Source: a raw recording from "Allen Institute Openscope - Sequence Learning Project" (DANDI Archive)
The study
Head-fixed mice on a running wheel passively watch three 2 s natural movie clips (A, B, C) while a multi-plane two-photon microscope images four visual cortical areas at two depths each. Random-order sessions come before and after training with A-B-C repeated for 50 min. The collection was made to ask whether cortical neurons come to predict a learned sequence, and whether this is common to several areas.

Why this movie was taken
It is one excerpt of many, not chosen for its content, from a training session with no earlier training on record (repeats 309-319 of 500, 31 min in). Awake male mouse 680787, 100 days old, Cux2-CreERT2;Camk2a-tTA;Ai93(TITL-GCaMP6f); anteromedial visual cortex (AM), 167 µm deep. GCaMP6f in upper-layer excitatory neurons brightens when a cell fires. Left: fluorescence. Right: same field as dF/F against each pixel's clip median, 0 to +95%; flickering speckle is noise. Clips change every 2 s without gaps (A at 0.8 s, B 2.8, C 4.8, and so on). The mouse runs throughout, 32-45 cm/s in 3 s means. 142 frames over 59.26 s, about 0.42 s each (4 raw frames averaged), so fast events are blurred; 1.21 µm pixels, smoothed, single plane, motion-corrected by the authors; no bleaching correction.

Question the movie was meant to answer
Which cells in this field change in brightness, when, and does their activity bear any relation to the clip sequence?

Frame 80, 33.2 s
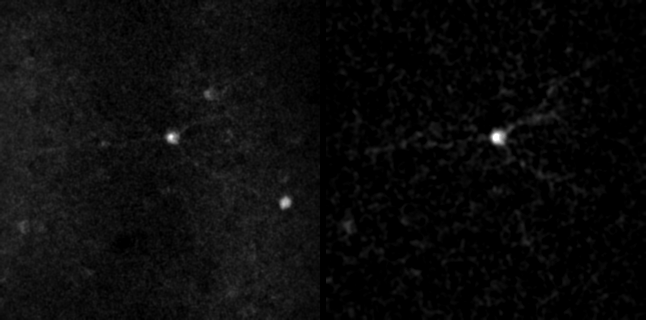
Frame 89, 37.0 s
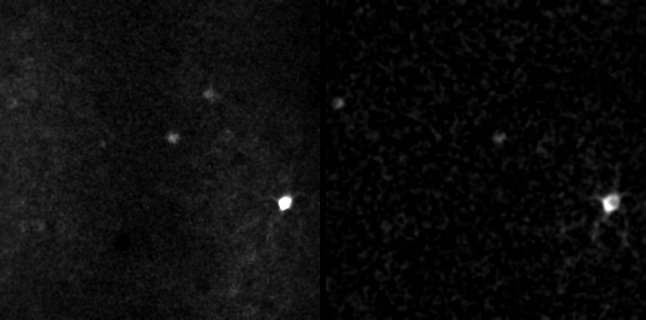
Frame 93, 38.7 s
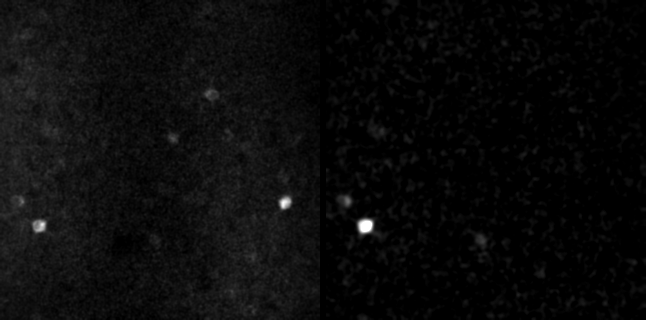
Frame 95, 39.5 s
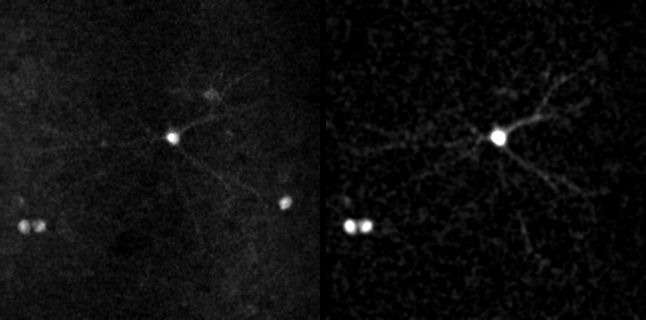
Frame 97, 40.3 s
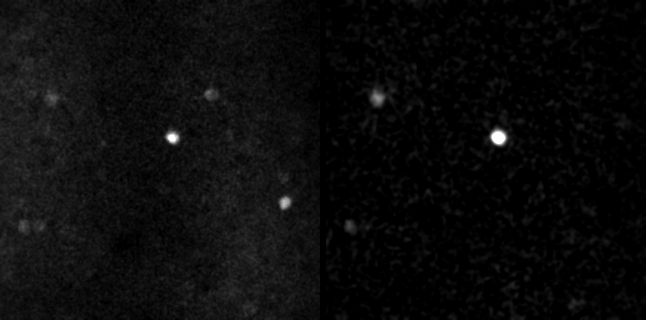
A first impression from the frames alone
Two distant cells share events, including an off-phase pair in clip C. By the notes and frames, the left-hand neighbour and the central cell both fire in early B around 33, 39.5, 45.4 (neighbour weak) and 57.2-57.6 s. In one cycle both also fire away from that phase: the neighbour at 42.0 s, 0.8-1.2 s into C, and the central cell from about 42.5 s. The off-phase pairing is informative because shared movie timing cannot easily explain it. The two cells may belong to one recurrent ensemble that the movie often recruits but that can also activate internally. In the cycle near 51 s the neighbour joins in early B without the central cell, so coupling is incomplete.

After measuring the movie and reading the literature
Two distant neurons' pairing: not shown beyond chance
Two brain cells about 0.2 mm apart sometimes light up close together, once away from their usual moment in the repeated film, but one minute of recording does not show that they do so more often than two separate, loosely film-driven cells would.

What could not be tested comes first: the other 490 repeats, grey periods of the same session and pupil are not available, so nine full cycles carry the case. One analysis went against my reading: a rank-based residual correlation gives p=0.008, uncorrected among about ten variants.

The two cells lie 211 µm apart in anteromedial visual cortex. The left cell makes brief events, mostly 0.3-0.7 s into clip B, in 7 of 10 presentations. The bright central cell decays slowly and fires in early B in 5 of 10, and also around A onset and in C.

The off-phase event is real. The left cell fires at 41.6-42.0 s, its largest event, and the central cell steps up at 42.4 s. The unsaturated rim shows the same step and neuropil is flat. The onsets are two frames (0.8 s) apart. Of four listed early-B pairings two are clear; at 33 s the left cell is barely active, and at 45.4 s the central cell was already firing. Each cell also fires alone at other times.

Is a link needed? Left events followed by a central onset number 5 of 10, against 3.3 expected with clip phase kept (p=0.14). Leaving out the event that prompted the finding, 4 of 9 against 3.0 (p=0.29); at one-frame precision, 3 of 10 against 2.8 (p=0.61). After removing each cell's cycle mean the linear correlation is 0.34 (p=0.07), and -0.09 without one cycle. Pairs this correlated are as common here as in shuffled data (1.7% against 1.6% of 234). Injected coupling with half the events missing was always detected.

The same cells ten days later, in random order, show r=0.07 once stimulus means are removed (p=0.32). That test detects weak injected coupling only 37% of the time, so it speaks against a strong lasting link, not a weak or temporary one.

Seen: event times in one pair. Inferred: two unreliable movie-driven neurons whose extra events overlapped. Untested: cause. A weak modulation shared by the two cells remains possible (cycle sums r=0.50), but not a gain change common to the field. Four-frame averaging limits timing to 0.42 s but cannot create the events; the short excerpt could make a coincidence look special.

Nearest opened work is PMC8376248, on coactive ensembles in awake mouse visual cortex, then PMC8397750, on timed, gain-variable movie episodes. Nothing new is established beyond them.

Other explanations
1. Weak shared modulation of these two cells (slow excitability, state), about 22%. For: cycle sums correlate at 0.50 over nine cycles; rank residual p=0.008. Against: it is not a field-wide gain: the mean residual of the 11 other hand-placed cells is uncorrelated with either (-0.02 left, -0.06 central) and removing it leaves r at 0.33. Running is steady. Pupil is unavailable.
2. Recurrent ensemble linking the two, about 12%. For: the same positive lean; the left cell usually precedes or joins (lag +1 frame, raw r 0.46, which includes movie timing). Against: no excess at one-frame precision (3 of 10 against 2.8); lags vary from 0 to 2 frames; large events occur in one cell only; no coupling found 10 days later, with low power for a weak or temporary link.
3. Artefact, cross-talk or processing, about 1%. Four-frame averaging limits timing to about 0.42 s and can blur order within a frame; it cannot make an event or a two-frame gap. Display clipping, smoothing (a few µm) and the single plane cannot join cells 211 µm apart; rim and neuropil are clean. The one-minute excerpt (9 full cycles) does limit the statistics and could make a coincidence look special.

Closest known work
Nearest opened: PMC8376248 (passages), Pérez-Ortega et al. 2021. Same: layer 2/3 visual cortex of awake mice, coactive cells in spontaneous and evoked activity, judged against circular-shift surrogates; some ensembles lasted weeks, some appeared in one session. Different: gratings and blue screen, many cells, established statistically.
- PMC8397750 (opened, passages), Xia et al. 2021. Same: brief timed episodes during repeated natural clips, variable in gain, overlapping between cells. Different: V1, GCaMP6s.
- PMC7728401 (opened, passages): model separating evoked from shared spontaneous activity in mouse visual cortex and zebrafish tectum. Different: gratings, GCaMP6s.
- PMC4725109 (opened, passages): noise correlations average 0.03 and fall with distance. Different: anaesthetised cat V1, spikes.
- PMC11015011 (not opened; search result): visual ensembles including inactivated cells.

Left as new: nothing established; only the unproven case of one AM pair in trained A-B-C sequences.

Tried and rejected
- Cross-talk, frame-wide noise, saturation: rejected.
- A field-wide active epoch: my first draft favoured this, because the largest population residuals fall at 39.0-39.8 and 41.8 s. That average included the two cells themselves; with them left out it is uncorrelated with both. Withdrawn.
- Whole-cycle shifts: the unshifted correlation is the highest of ten (smoothed 0.33, next 0.17), which speaks mildly against my reading.
- Among 78 pairs of 13 hand-placed cells this pair ranks third in residual r.
- Base rate elsewhere: in one PM and two LM movies 6-13% of far pairs reach r 0.34, against 2.5-2.7% shuffled, so shared residual activity exists in this dataset; source not separated.
- Same cells in rec_16014807: local registration r 0.73 and 0.80, same shift. The central cell there answers 0 of 7 early-B and 4 of 7 early-C windows, in two bouts: not claimed as retuning.

